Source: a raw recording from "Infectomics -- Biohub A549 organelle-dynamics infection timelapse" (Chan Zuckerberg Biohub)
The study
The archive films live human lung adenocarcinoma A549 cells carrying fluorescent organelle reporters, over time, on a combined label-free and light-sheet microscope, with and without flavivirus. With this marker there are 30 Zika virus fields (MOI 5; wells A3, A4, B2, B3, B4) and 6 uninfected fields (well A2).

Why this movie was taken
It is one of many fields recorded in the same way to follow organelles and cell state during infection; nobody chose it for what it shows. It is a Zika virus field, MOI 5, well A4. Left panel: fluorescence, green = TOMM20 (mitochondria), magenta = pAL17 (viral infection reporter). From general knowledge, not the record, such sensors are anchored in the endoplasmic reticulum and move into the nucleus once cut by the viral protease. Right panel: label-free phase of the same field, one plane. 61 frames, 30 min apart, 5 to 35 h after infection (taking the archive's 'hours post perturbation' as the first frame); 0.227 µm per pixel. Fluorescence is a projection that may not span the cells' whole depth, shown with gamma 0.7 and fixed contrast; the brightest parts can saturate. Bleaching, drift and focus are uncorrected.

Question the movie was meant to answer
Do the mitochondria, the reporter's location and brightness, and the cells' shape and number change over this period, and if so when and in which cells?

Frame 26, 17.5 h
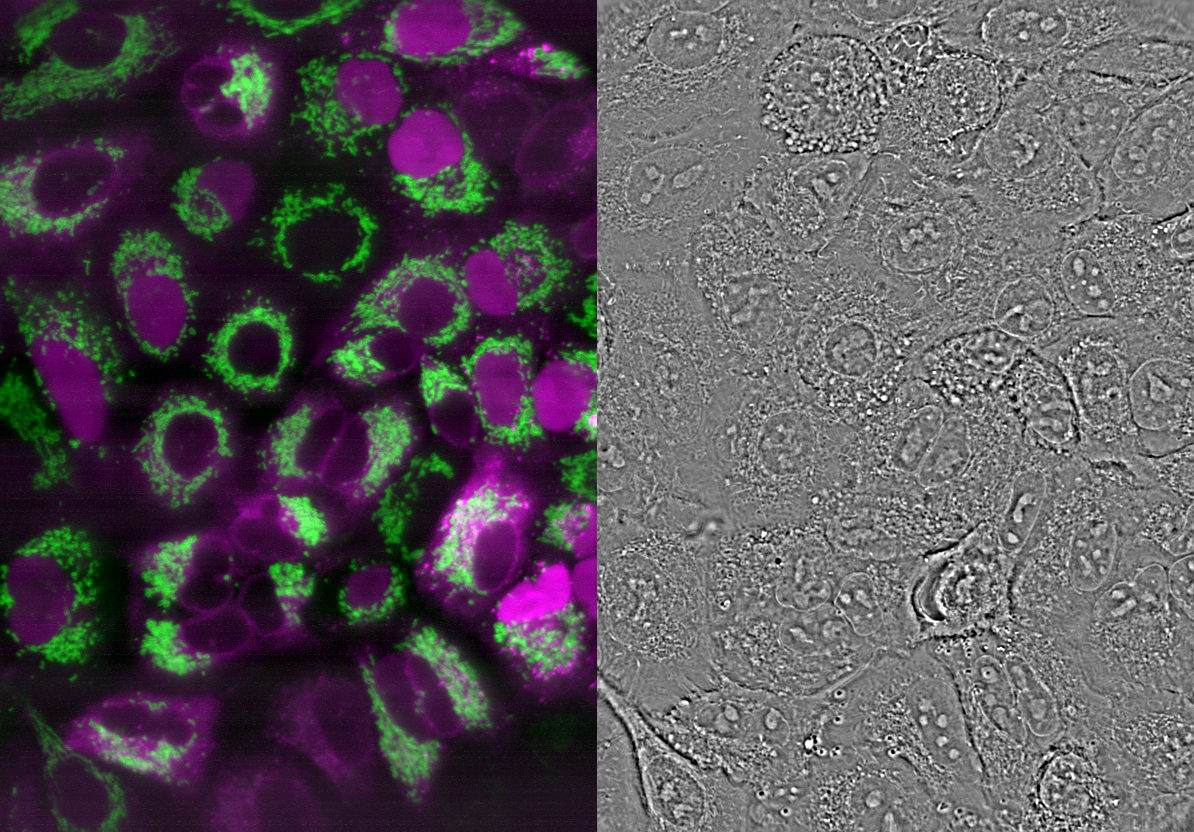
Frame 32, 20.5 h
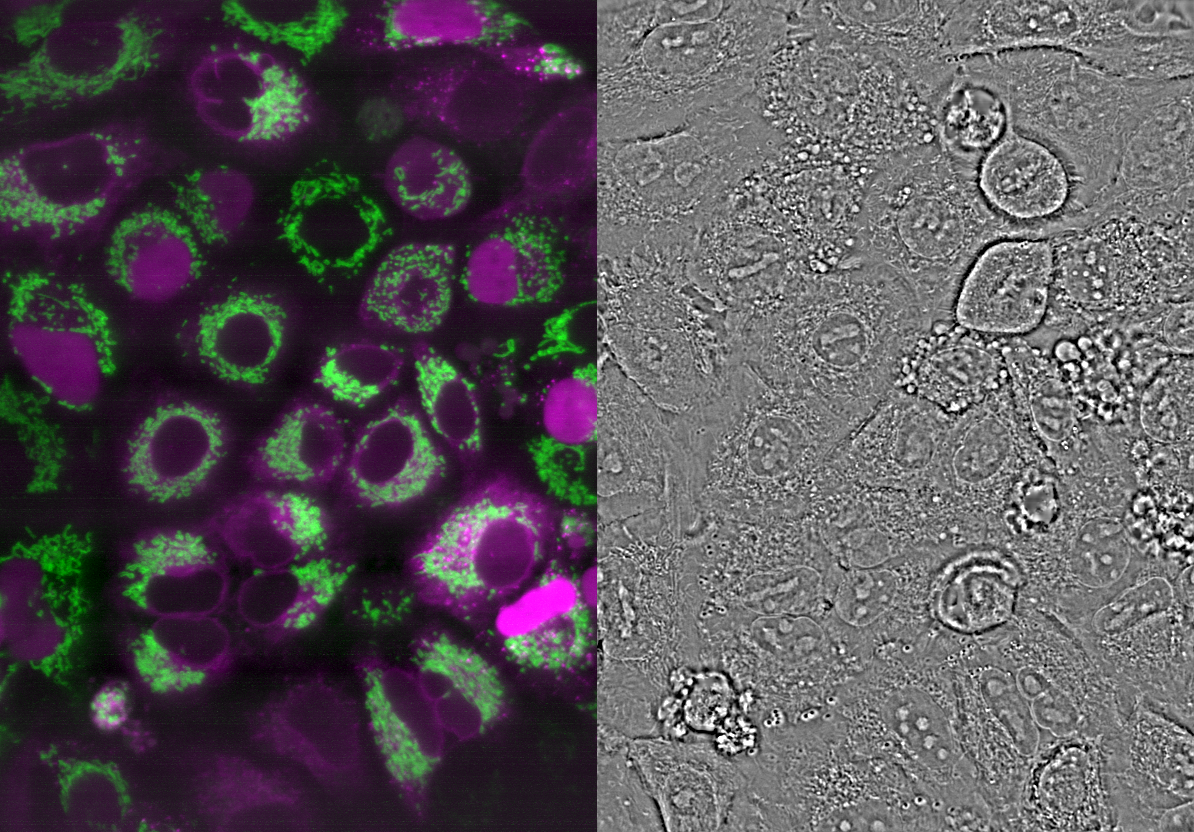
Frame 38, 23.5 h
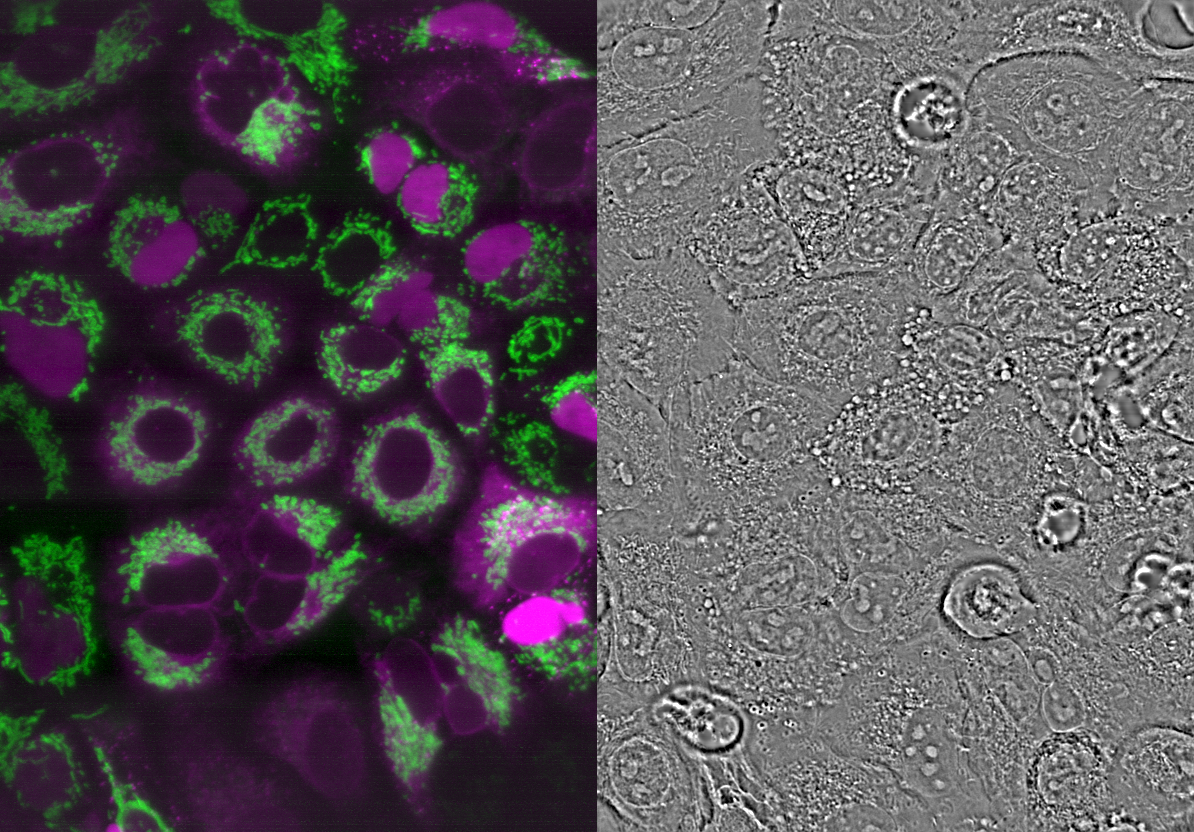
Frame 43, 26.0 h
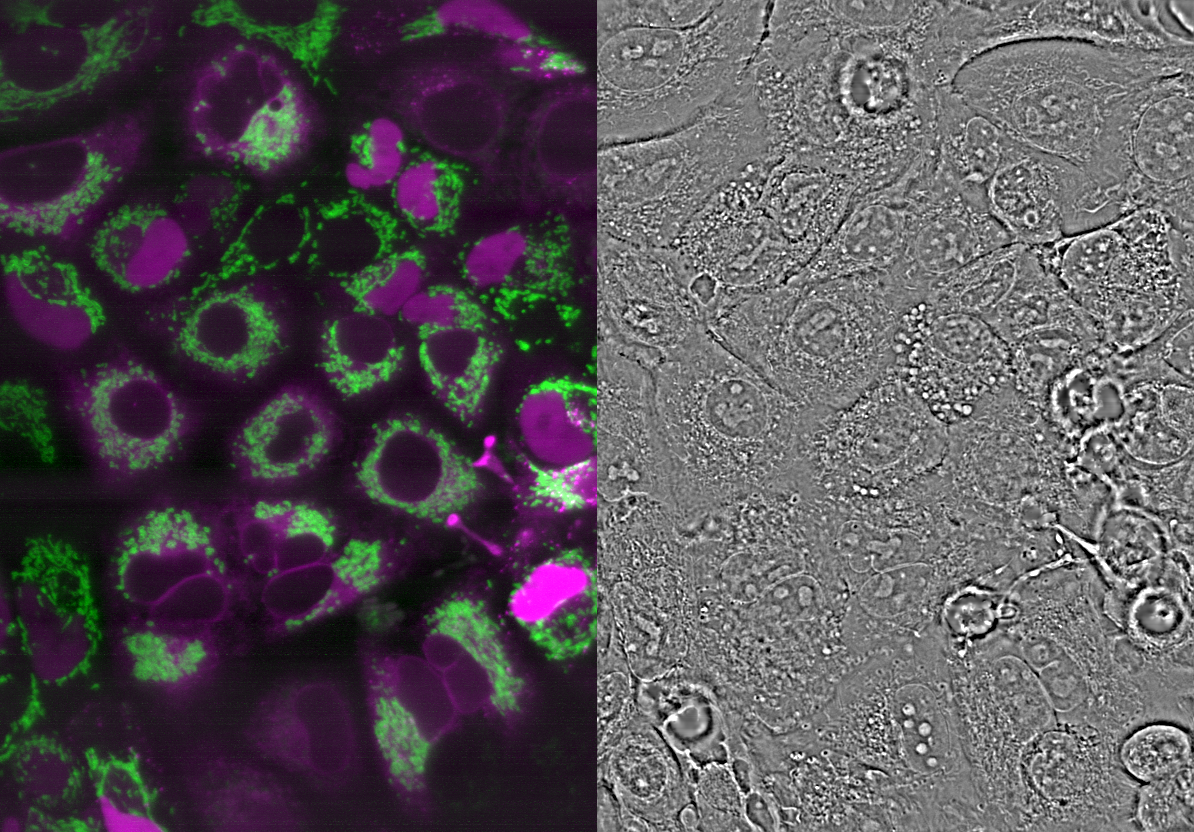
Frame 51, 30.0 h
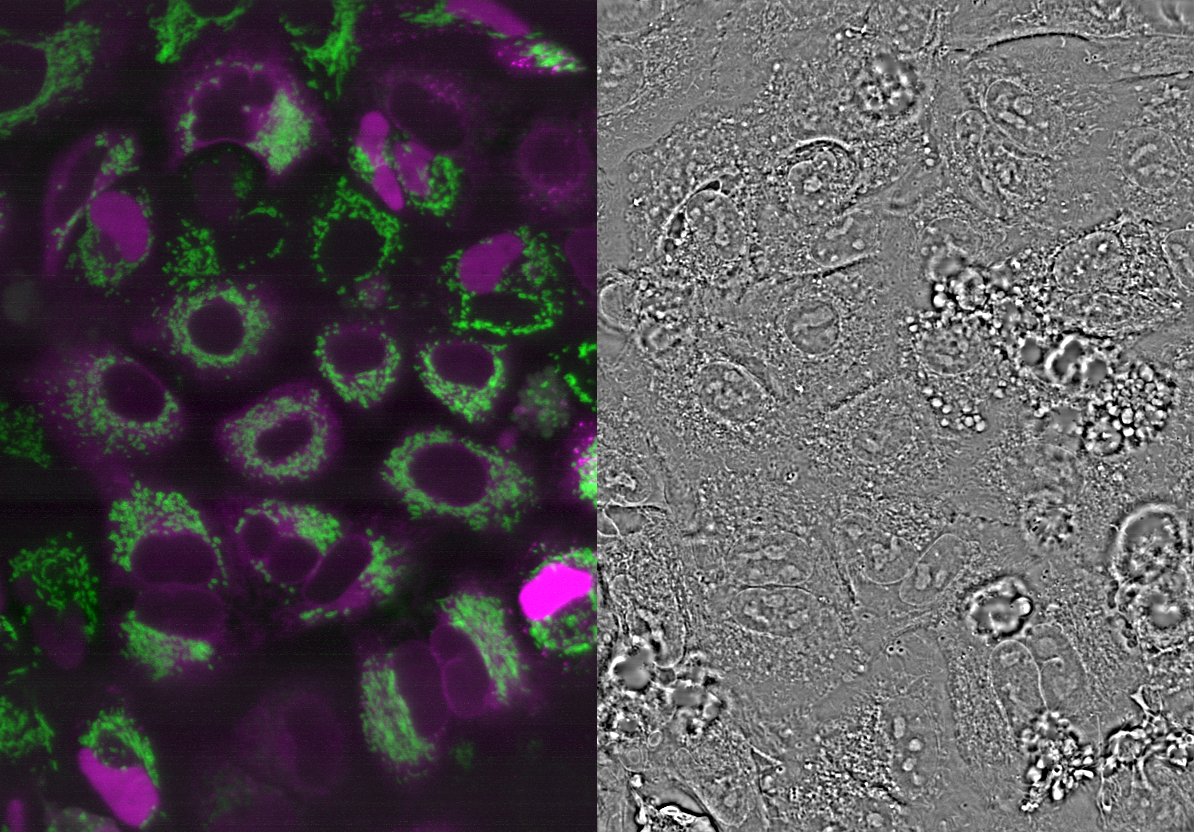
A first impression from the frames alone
Nuclear pAL17 becomes bright only after division in one family, then both sisters die within about an hour of each other. Seen: before rounding this cell's nucleus looks only moderately filled, dimmer than its neighbour that also divides. After the 21.5 h split both daughter nuclei become clearly bright from about 22.5 h, and both die by 29 to 30 h. Simple re-import of reporter already in the mother's nucleus does not obviously explain a higher level in the daughters. Inference: mitotic ER and envelope disassembly may expose anchored reporter to protease, or smaller daughter nuclei may concentrate it. The near-synchronous deaths suggest an inherited dose or timer. Control within the movie: daughters of the 33 to 34.5 h divisions stay dark, so mitosis alone is not enough.

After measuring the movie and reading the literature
Infection reporter was already rising before division
In one Zika-infected cell the infection reporter was already moving into the nucleus for about six hours before the cell divided; its two daughters became only moderately brighter, and their deaths about an hour apart were not matched in the other two sister pairs whose deaths could be timed.

The claim: one Zika-infected family became reporter-bright only after dividing, and both sisters then died nearly together, suggesting that mitosis exposes reporter to protease and that a death timer is inherited.

First, what could not be tested. There is no uncleavable reporter, no depth-resolved whole-cell total, and no usable nuclear measurement during the 1.5 h of mitosis. Cause is therefore inferred, not shown.

The family is real. The mother rounds at 20.5 h and splits by 21.5 h; both daughters hold nuclear pAL17; one is fragmented at 29.0 h and the other by 30.0 h.

But the nucleus did not wait for division. Its signal doubled from 115 at 13.5 h to 233 at 19.5 h while the perinuclear signal fell. The daughters measured about 250-290, roughly 1.3 times the mother. Whether that is above or below her own trend depends on the frames fitted: three of five windows put the daughters below, two put them on it or up to about 6% above; none gives a large jump. Integrated over both nuclei the signal does exceed the mother's (553, peaking at 718, against 511-534), with little change in projected area. That measurement is against a pure re-import account and is read here as continued accumulation.

Other cells favour that reading. Two of two measured non-dividing neighbours filled without mitosis. The upper mother was bright before division and her daughters together only regained her level. In B4, a dark mother's daughters were back at her level 2 h after division and then climbed together to about 290; one of them read 36% higher just after division, transiently. One uninfected division gave dark daughters. The dark daughters at 33-34.5 h are no control, because filming stops too soon.

Death timing: one of three timed pairs is near-synchronous. The upper sisters part by at least 4 h, the B4 sisters by about 5-6 h. Three pairs neither establish nor exclude a correlation.

Artefacts: the projection may not span the nuclei and thickness changes after rounding, so the 1.3-fold increase and the integrated excess could partly come from projection. The smooth pre-mitotic doubling, against falling whole-frame signal, is hard to explain that way.

The account is ordinary: gradual nuclear accumulation carried through a division, in one family. Similar accumulation is published for a dengue reporter (PMC9640912); sister correlations in death are known under drug or toxin (PMC6303304, PMC6039982). No source paper exists.

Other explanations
1. Mitotic mixing adds extra cleavage: about 9%. For: integrated excess of 4-8% at first measurement and about 35% at peak; weak excess in 2 of 5 fits. Against: 2 of 2 measured non-dividers fill; B4 sisters are flat for about 1.5-2 h after division; the upper family (1 pair) shows essentially no gain.
2. Concentration in smaller nuclei: about 4%. Against: summed projected area is nearly unchanged. Thickness unmeasured, so volume could still differ.
3. Projection or segmentation artefact as the whole of the daughters' increase: about 4%. It may set the size of the 1.3x rise, but cannot easily give the smooth pre-mitotic doubling.

DEATH TIMING, judged separately: 1 of 3 timed pairs is near-synchronous. Gaps 1 h here, at least 4 h in the upper family, about 5-6 h in B4 (lost about 24.5-25 h vs gone by 30.5 h). A further A3 pair was not death-timed; its nuclear signals went from 507/565 to 171/794, the dim sister appearing enclosed by a neighbour. Three pairs cannot show or exclude a correlation; no comparison with unrelated cells was made.

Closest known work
PMC9640912 (opened, passages only), the nearest: ER-anchored, NLS-bearing flavivirus protease reporter, live cells. Same: gradual, roughly linear nuclear accumulation in infected cells, none in mock. Differs: dengue, U2OS, another construct; division not addressed in the passages returned. What is left as new here is only a description of one family carrying the rise through a division.
PMC6303304 (opened, passages): sister leukaemia cells' times to death correlate under vincristine; no virus, many pairs.
PMC6039982 (opened, passages): A549 sisters share death modality under yessotoxin; modality, not virus timing.
PMC5180086 (not opened, abstract): Zika mitotic abnormalities and apoptosis in neural progenitors.
PMC12336820 (not opened, abstract): reporter study of orthoflavivirus protease activity.

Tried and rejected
Automatic splitting of touching daughter nuclei at f36-41 failed; only sums kept. Smaller projected nuclei as cause: rejected. Bleaching and display scaling: wrong direction. A single trend fit as decisive: dropped, since the answer depends on the window. Family disc total: not clean because area and neighbours change. Dark daughters at 33-34.5 h as a control: too little time left. Sister synchrony as a rule: not found. Searches on sister fate in virus infection and re-import after division gave nothing direct.

